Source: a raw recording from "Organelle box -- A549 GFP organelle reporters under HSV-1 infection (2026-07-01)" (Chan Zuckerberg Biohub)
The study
Live A549 human lung adenocarcinoma cells, each well carrying one GFP-tagged organelle marker, were left uninfected or given mCherry-tagged herpes simplex virus 1 (HSV-1) at MOI 3. The collection records organelle reporters, cell shape, virus signal and nuclei together. For this marker there are 16 infected fields (well B6) and 9 uninfected fields (well A6); fields of one well may overlap and are not independent replicates.

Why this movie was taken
It is one infected field of the CLTA set, not chosen for what it shows. Top left: GFP-CLTA, marking clathrin-coated vesicles (maximum projection, which may not span the cells' whole depth). Top right: label-free phase, one plane. Bottom left: the virus's mCherry, which fills infected cells, one plane. Bottom right: Hoechst (DNA), one plane. Spinning-disk confocal, 0.351 µm per pixel; 7 frames, at 0, 3, 6, 9, 12, 15 and 18 h after virus was added. Cells can move, divide or detach unseen between frames. Fluorescence is shown at fixed contrast with gamma 0.7, and the brightest parts can saturate; bleaching, drift and focus are uncorrected.

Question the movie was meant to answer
Over 18 h after HSV-1 is added, do the clathrin marker, cell shape, nuclei and virus signal change, and if so when and in which cells?

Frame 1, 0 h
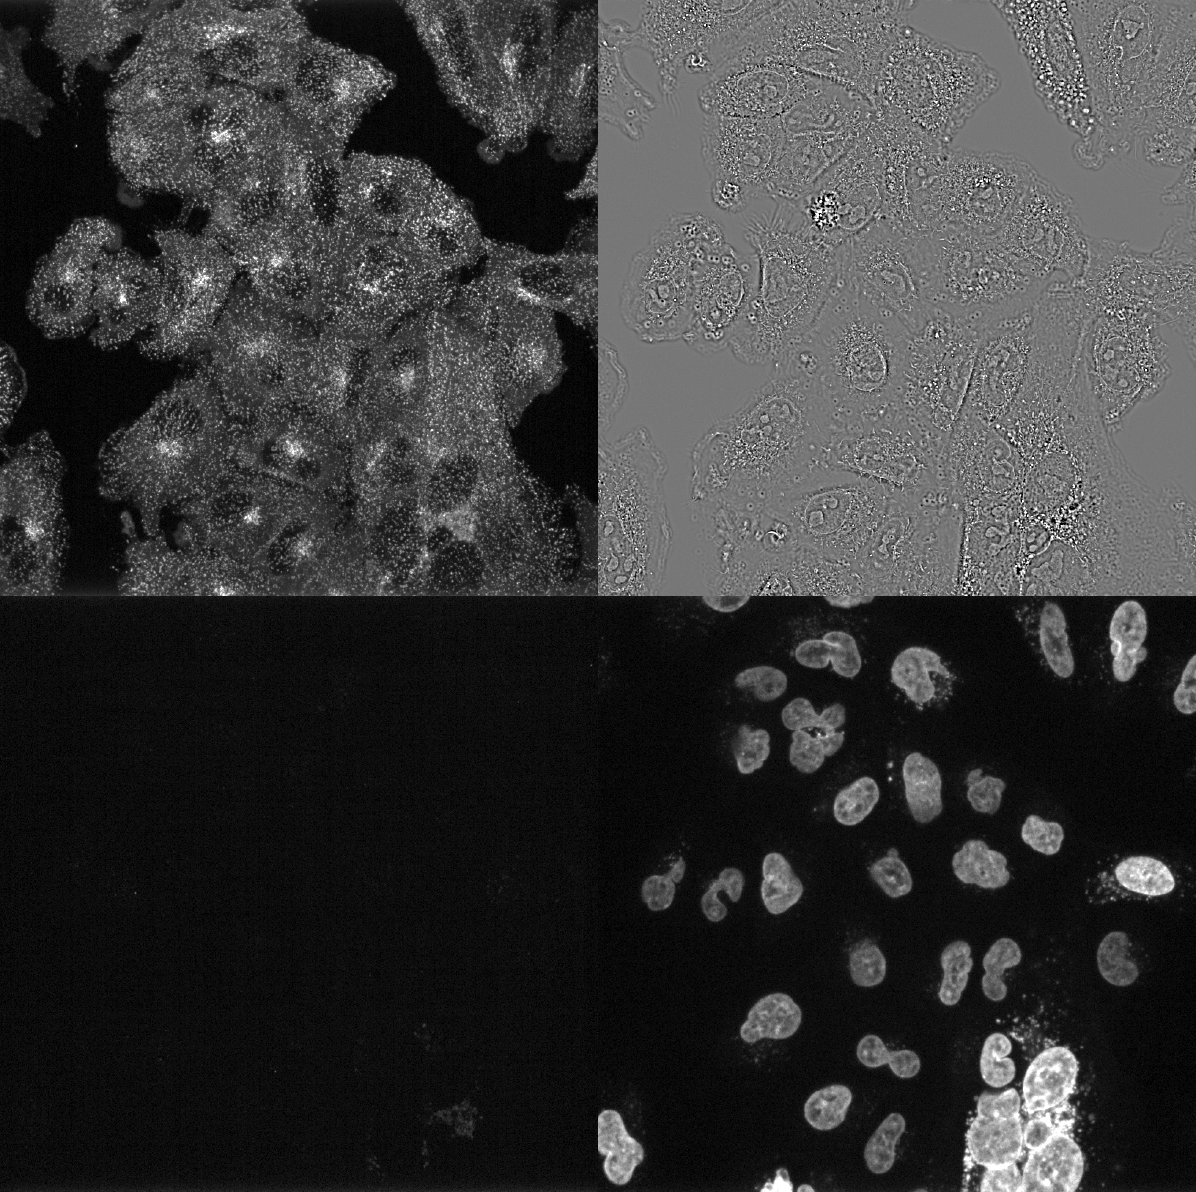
These A549 cells form a flat epithelial island whose members constantly sort membrane with clathrin, and the experiment asks whether HSV-1 disturbs that traffic as it takes over the cell. Clathrin light chain A is part of the triskelions that build coats at the plasma membrane, for endocytosis, and at the trans-Golgi network and endosomes, for sorting. GFP-CLTA shows both expected pools: fine puncta scattered across each cell, and a dense juxtanuclear cluster that is probably Golgi and endosomal clathrin.

In other work, HSV-1 capsids dock at nuclear pores and release DNA into the nucleus, where viral genes are expressed in waves and replication compartments grow. New particles later acquire their envelopes on Golgi- or endosome-derived membranes, so the juxtanuclear pool is worth watching.

At 0 h no cell shows clear viral expression. The faint mCherry texture sits with a crowded group of nuclei with unusually strong Hoechst and granular cytoplasmic staining, so it is more likely autofluorescence or bleed-through than early infection. Most cells are spread and attached, with nucleoli visible in phase. Many nuclei are already lobed or bilobed, so irregular outlines cannot later be credited to the virus by themselves. This is effectively the pre-expression baseline.

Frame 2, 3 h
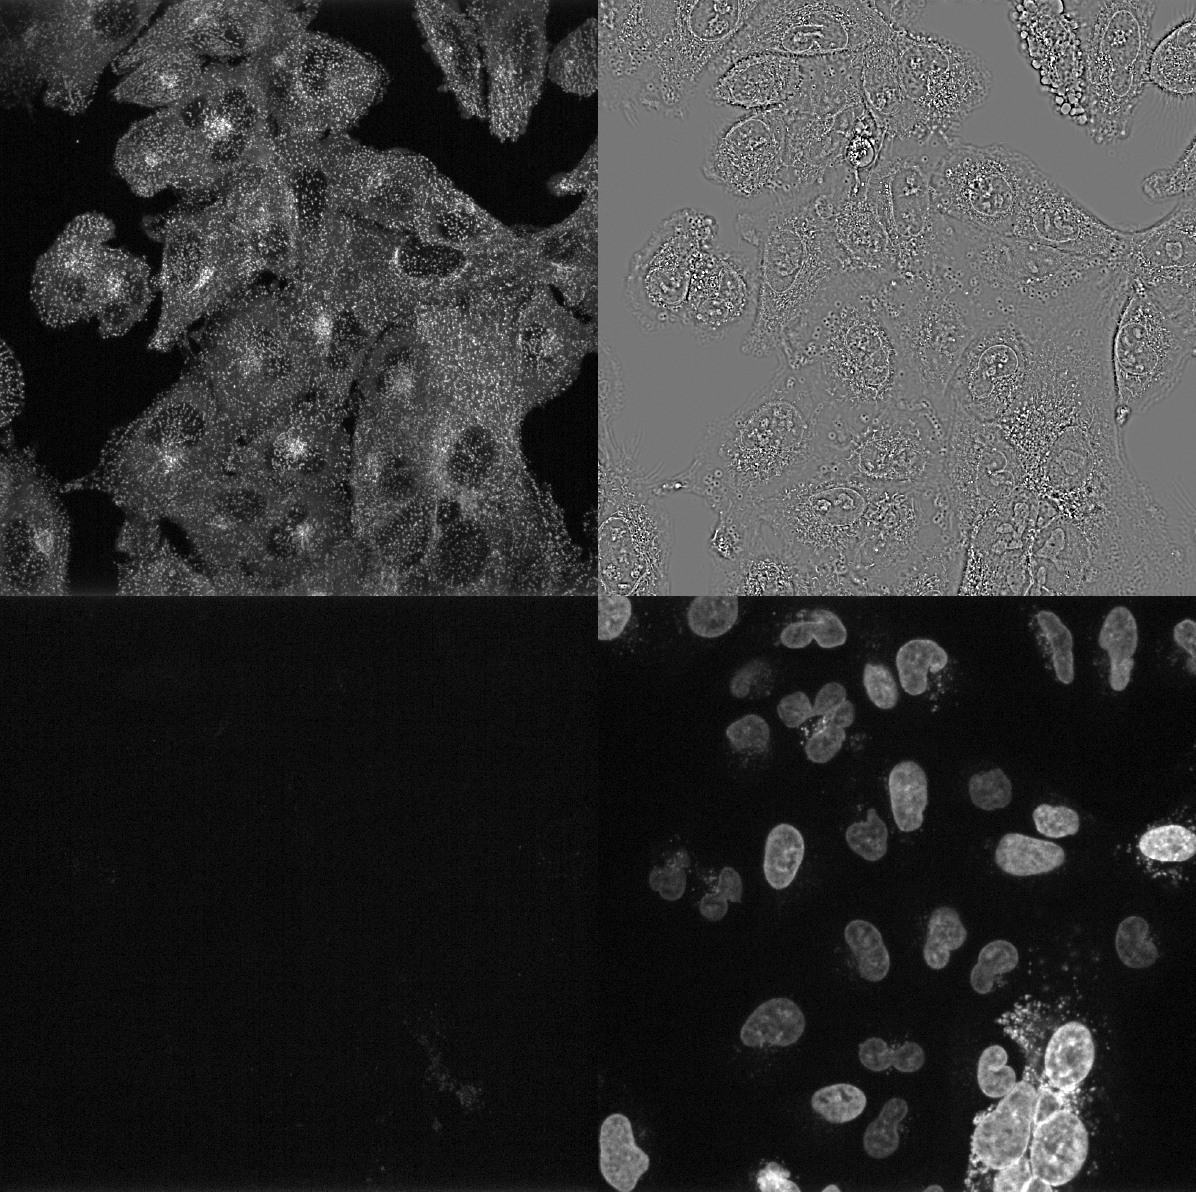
At 3 h viral expression is at the edge of detection. One narrow, refractile cell beside the multilobed nucleus of the upper island carries an extremely faint, even mCherry fill that follows its outline and was absent at 0 h, perhaps the first reporter made from genomes that have reached a nucleus; all other cells remain at background. The granular mCherry texture is different: it has shifted with the cytoplasmic Hoechst granules of the strongly stained cells, and similar granular spots occur in uninfected fields, which strengthens the autofluorescence or bleed-through reading.

The epithelial cells are moving: they shift relative to one another, gaps in the island change shape, and one edge cell narrows and acquires a thick, refractile border. The granular cell at the upper edge now has a beaded, blebbed outline but keeps an intact nucleus, suggesting stress of unknown cause.

Clathrin puncta persist across the cells. Several juxtanuclear clusters look weaker or more dispersed, while others stay compact; one cell has a short, bright clathrin arc beside its nucleus. This may be Golgi or endosome repositioning, though bleaching or focus could contribute. Nuclear shape shows no consistent infection-like change.

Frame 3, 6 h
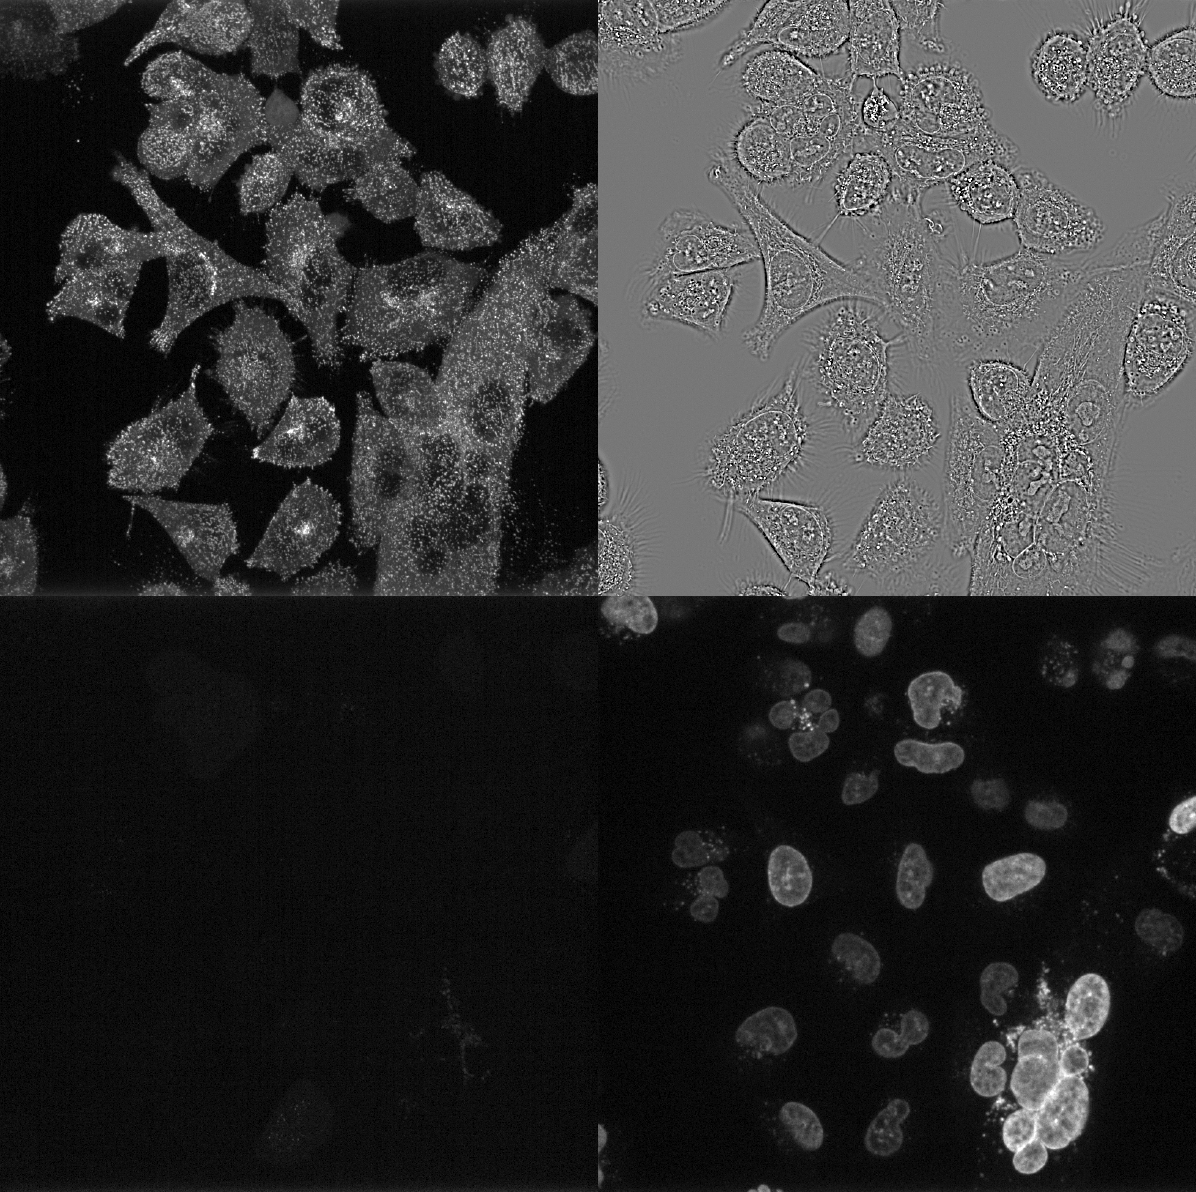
The infection becomes clearly visible now: viral mCherry faintly fills at least five whole cells, most clearly the one with the multilobed nucleus in the upper island and a lone cell near the lower edge, but also retracted cells at the upper right and right edge. In the upper island the fill is even across the multilobed cell and the narrow neighbour that was faint at 3 h, so these may have joined or may merely overlap at equal levels.

The epithelial sheet has also come apart. Cells that covered 77% of the field at 0 and 3 h now cover 59%, with wide gaps, spiky edges and thin retraction fibres, while uninfected fields keep spreading over the same 6 h. The contraction therefore belongs to the infected well, but many retracted cells show no mCherry, so they may be infected below detection or responding to infected neighbours. The strongly Hoechst-stained group remains broad, yet one flank has already drawn in, leaving fibres and scattered clathrin puncta on the substrate.

Clathrin coats persist. Puncta look denser in contracted cells, probably because the cells are thicker in projection, and the lower mCherry-positive cell keeps a compact juxtanuclear cluster. Nuclei are not consistently reshaped, but typical nuclear Hoechst has fallen to about 40% of its 0 h level, against 80-90% in uninfected fields; nuclei lifted out of the plane by contraction may contribute.

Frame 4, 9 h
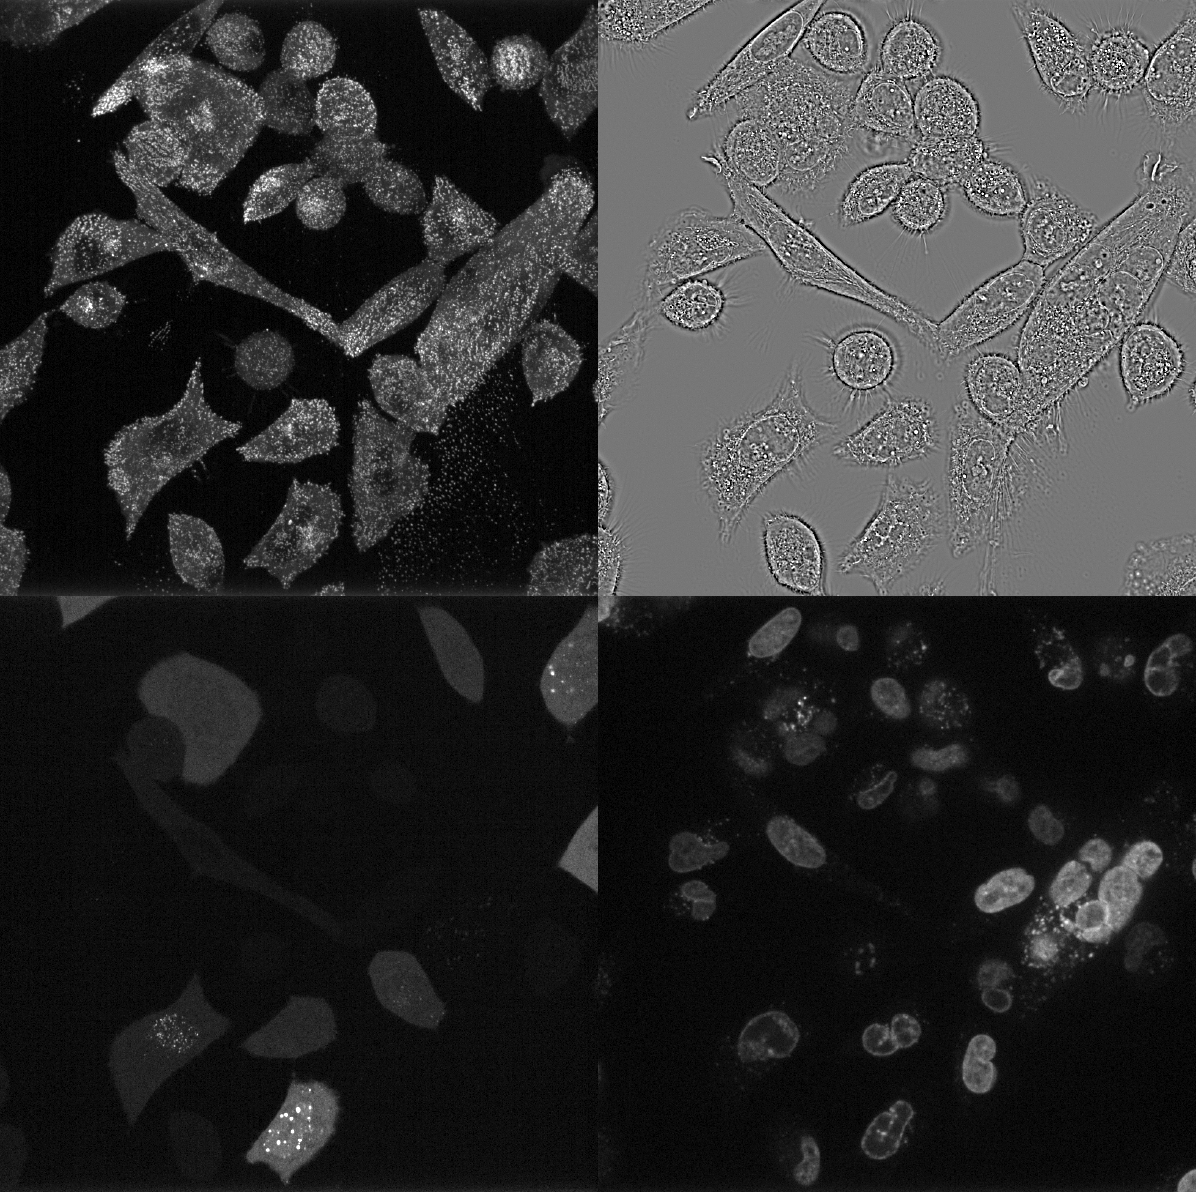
Viral gene expression is now well established but out of step between cells. The faint cells of 6 h are clearly mCherry-positive, confirming infection there, and several others have joined them, while the elongated cell is barely above background and many rounded cells remain dim.

In several strongly positive cells the nucleus is being remodelled: Hoechst has thinned inside and gathered at the rim, probably because viral replication compartments are pushing host chromatin aside, as live imaging shows in other HSV-1-infected cells (PMC6832731). In two lower cells, mCherry puncta lie over these nuclei, perhaps as sites of viral protein or capsid assembly. The strongly Hoechst-stained group, still without mCherry fill, keeps filled nuclei.

That group has now retracted much further. It has pulled its nuclei and cytoplasm away from most of its former footprint, greatly enlarging the field of clathrin puncta left on the vacated substrate, probably in adherent membrane remnants. Cells cover only 47% of the field, and more have rounded, including mCherry-dim ones, so rounding does not track reporter strength.

Clathrin puncta persist in infected cells. The juxtanuclear cluster survives in the large upper infected cell but looks weaker in the brightest lower one, so there is no uniform clathrin response yet.

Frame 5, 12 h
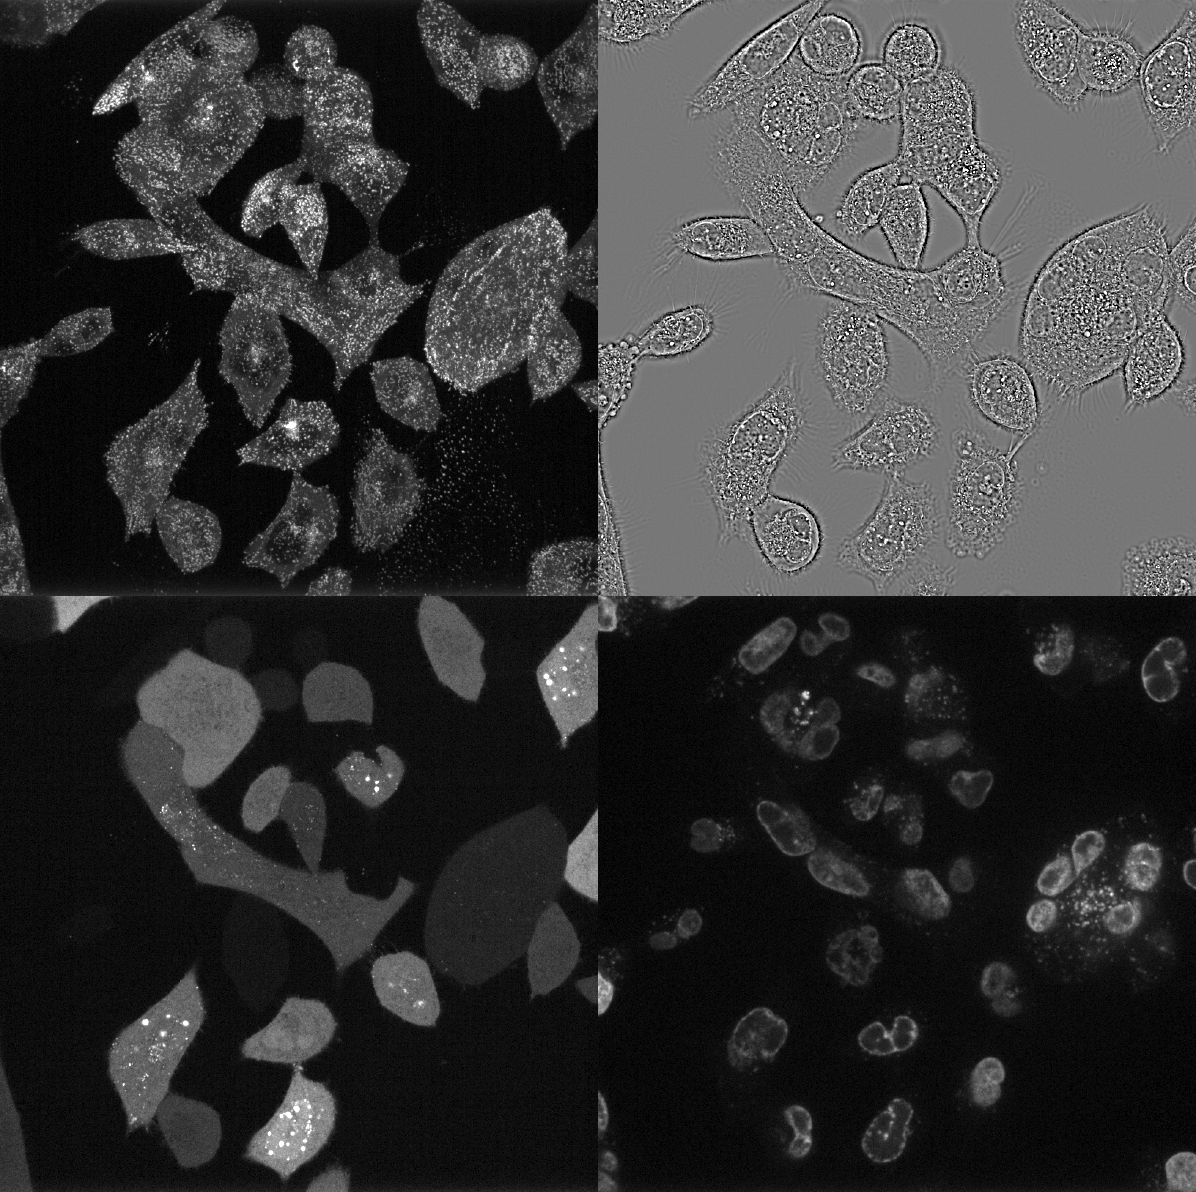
Viral expression is now widespread: mCherry has brightened in the cells already positive and fills several upper-centre cells that were dim or negative, though a few stay near background. Bright puncta appear in more cells. In the lower-left cell, larger ones have joined the fine puncta over the nucleus, and others lie in the cytoplasm, perhaps viral protein or particles moving outward. Hoechst rims are sharper in several positive cells, supporting continued chromatin displacement.

Cells are probably fusing too: the elongated cell now belongs to one continuous, evenly mCherry-filled body containing about three nuclei, as expected if viral glycoproteins joined neighbours, although tight overlap remains possible. The strongly Hoechst-stained "group" is better read as one multinucleate cell: it has rounded into a single outline and is now faintly mCherry-positive.

Several rounded cells have re-spread, so that rounding was partly reversible. Clathrin puncta persist, and one lower infected cell has gathered a bright juxtanuclear cluster, arguing against uniform loss of that pool.

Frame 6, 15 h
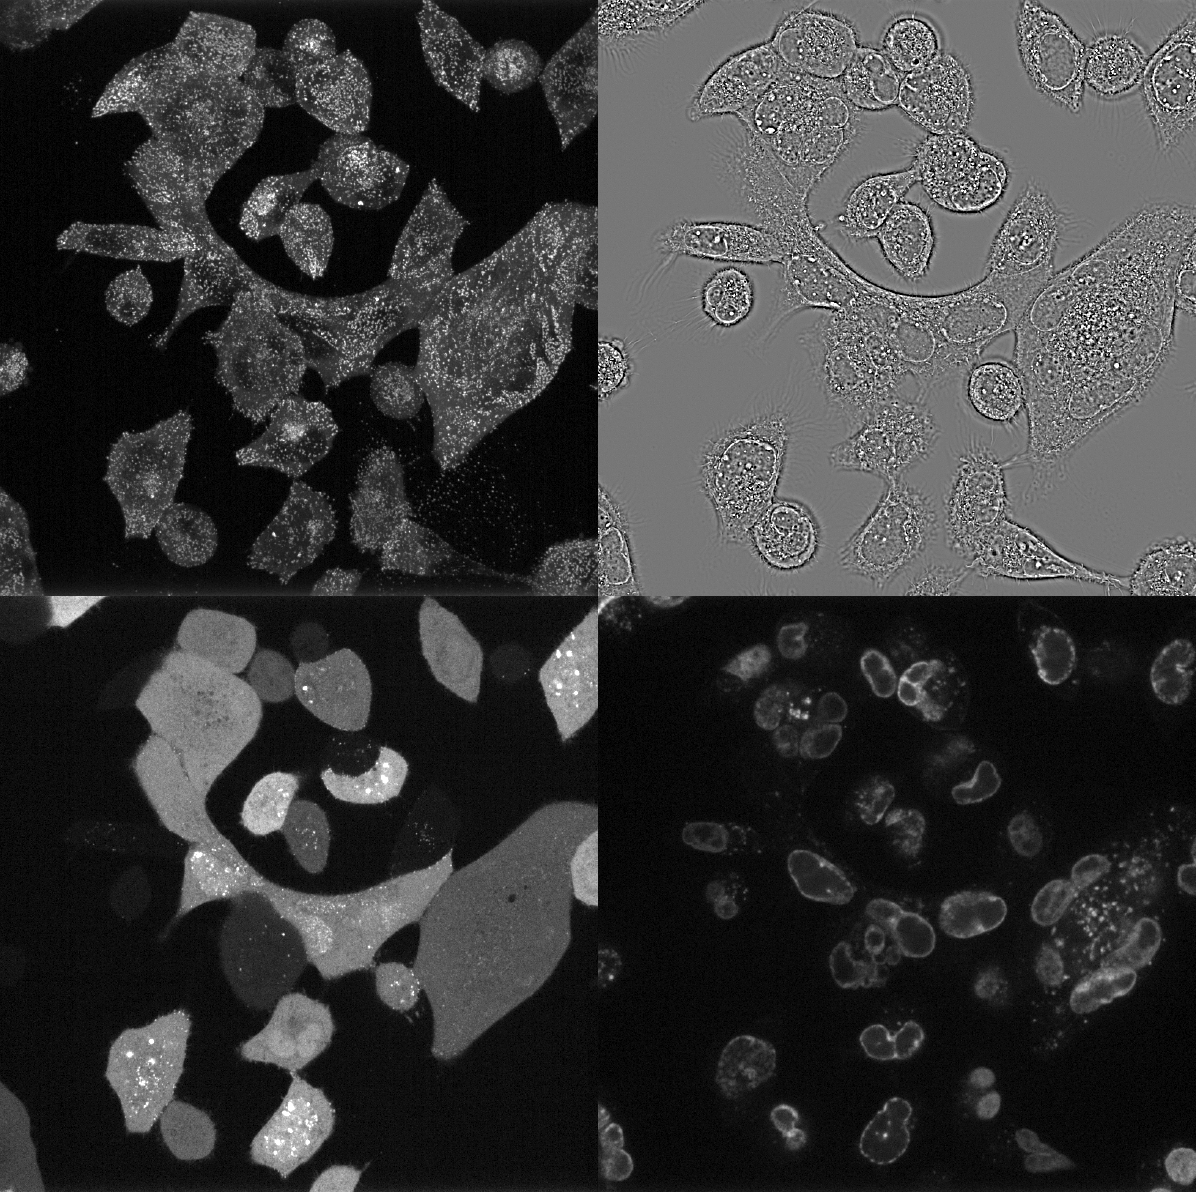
Viral output is still rising. mCherry has strengthened in the joined elongated body, whose upper end now matches the large upper cell in brightness. A dark seam still runs along part of their border, so matching brightness does not by itself show that their cytoplasm has mixed. The better candidate for new fusion is the giant multinucleate cell, which has re-spread and brightened evenly; the separate, brighter mCherry-positive neighbour beside it is no longer distinguishable, so it may have been absorbed, although overlap or movement between frames remains possible. Sharp steps in mCherry against other touching cells show that contact alone does not join them.

In the elongated body, mCherry is now concentrated in fine grains over two nuclei, while Hoechst outlines large, clear nuclei, consistent with viral assembly in chromatin-depleted interiors. Fine puncta also appear in some otherwise dim cells, perhaps particles received from neighbours or early local production.

Clathrin puncta persist in the fused bodies. The bright juxtanuclear cluster in the lower infected cell has partly loosened but is still more concentrated than at 9 h, so that pool is being reorganised rather than lost. Shape still varies: one infected cell beside the giant rounded, while an upper cell spread as it brightened.

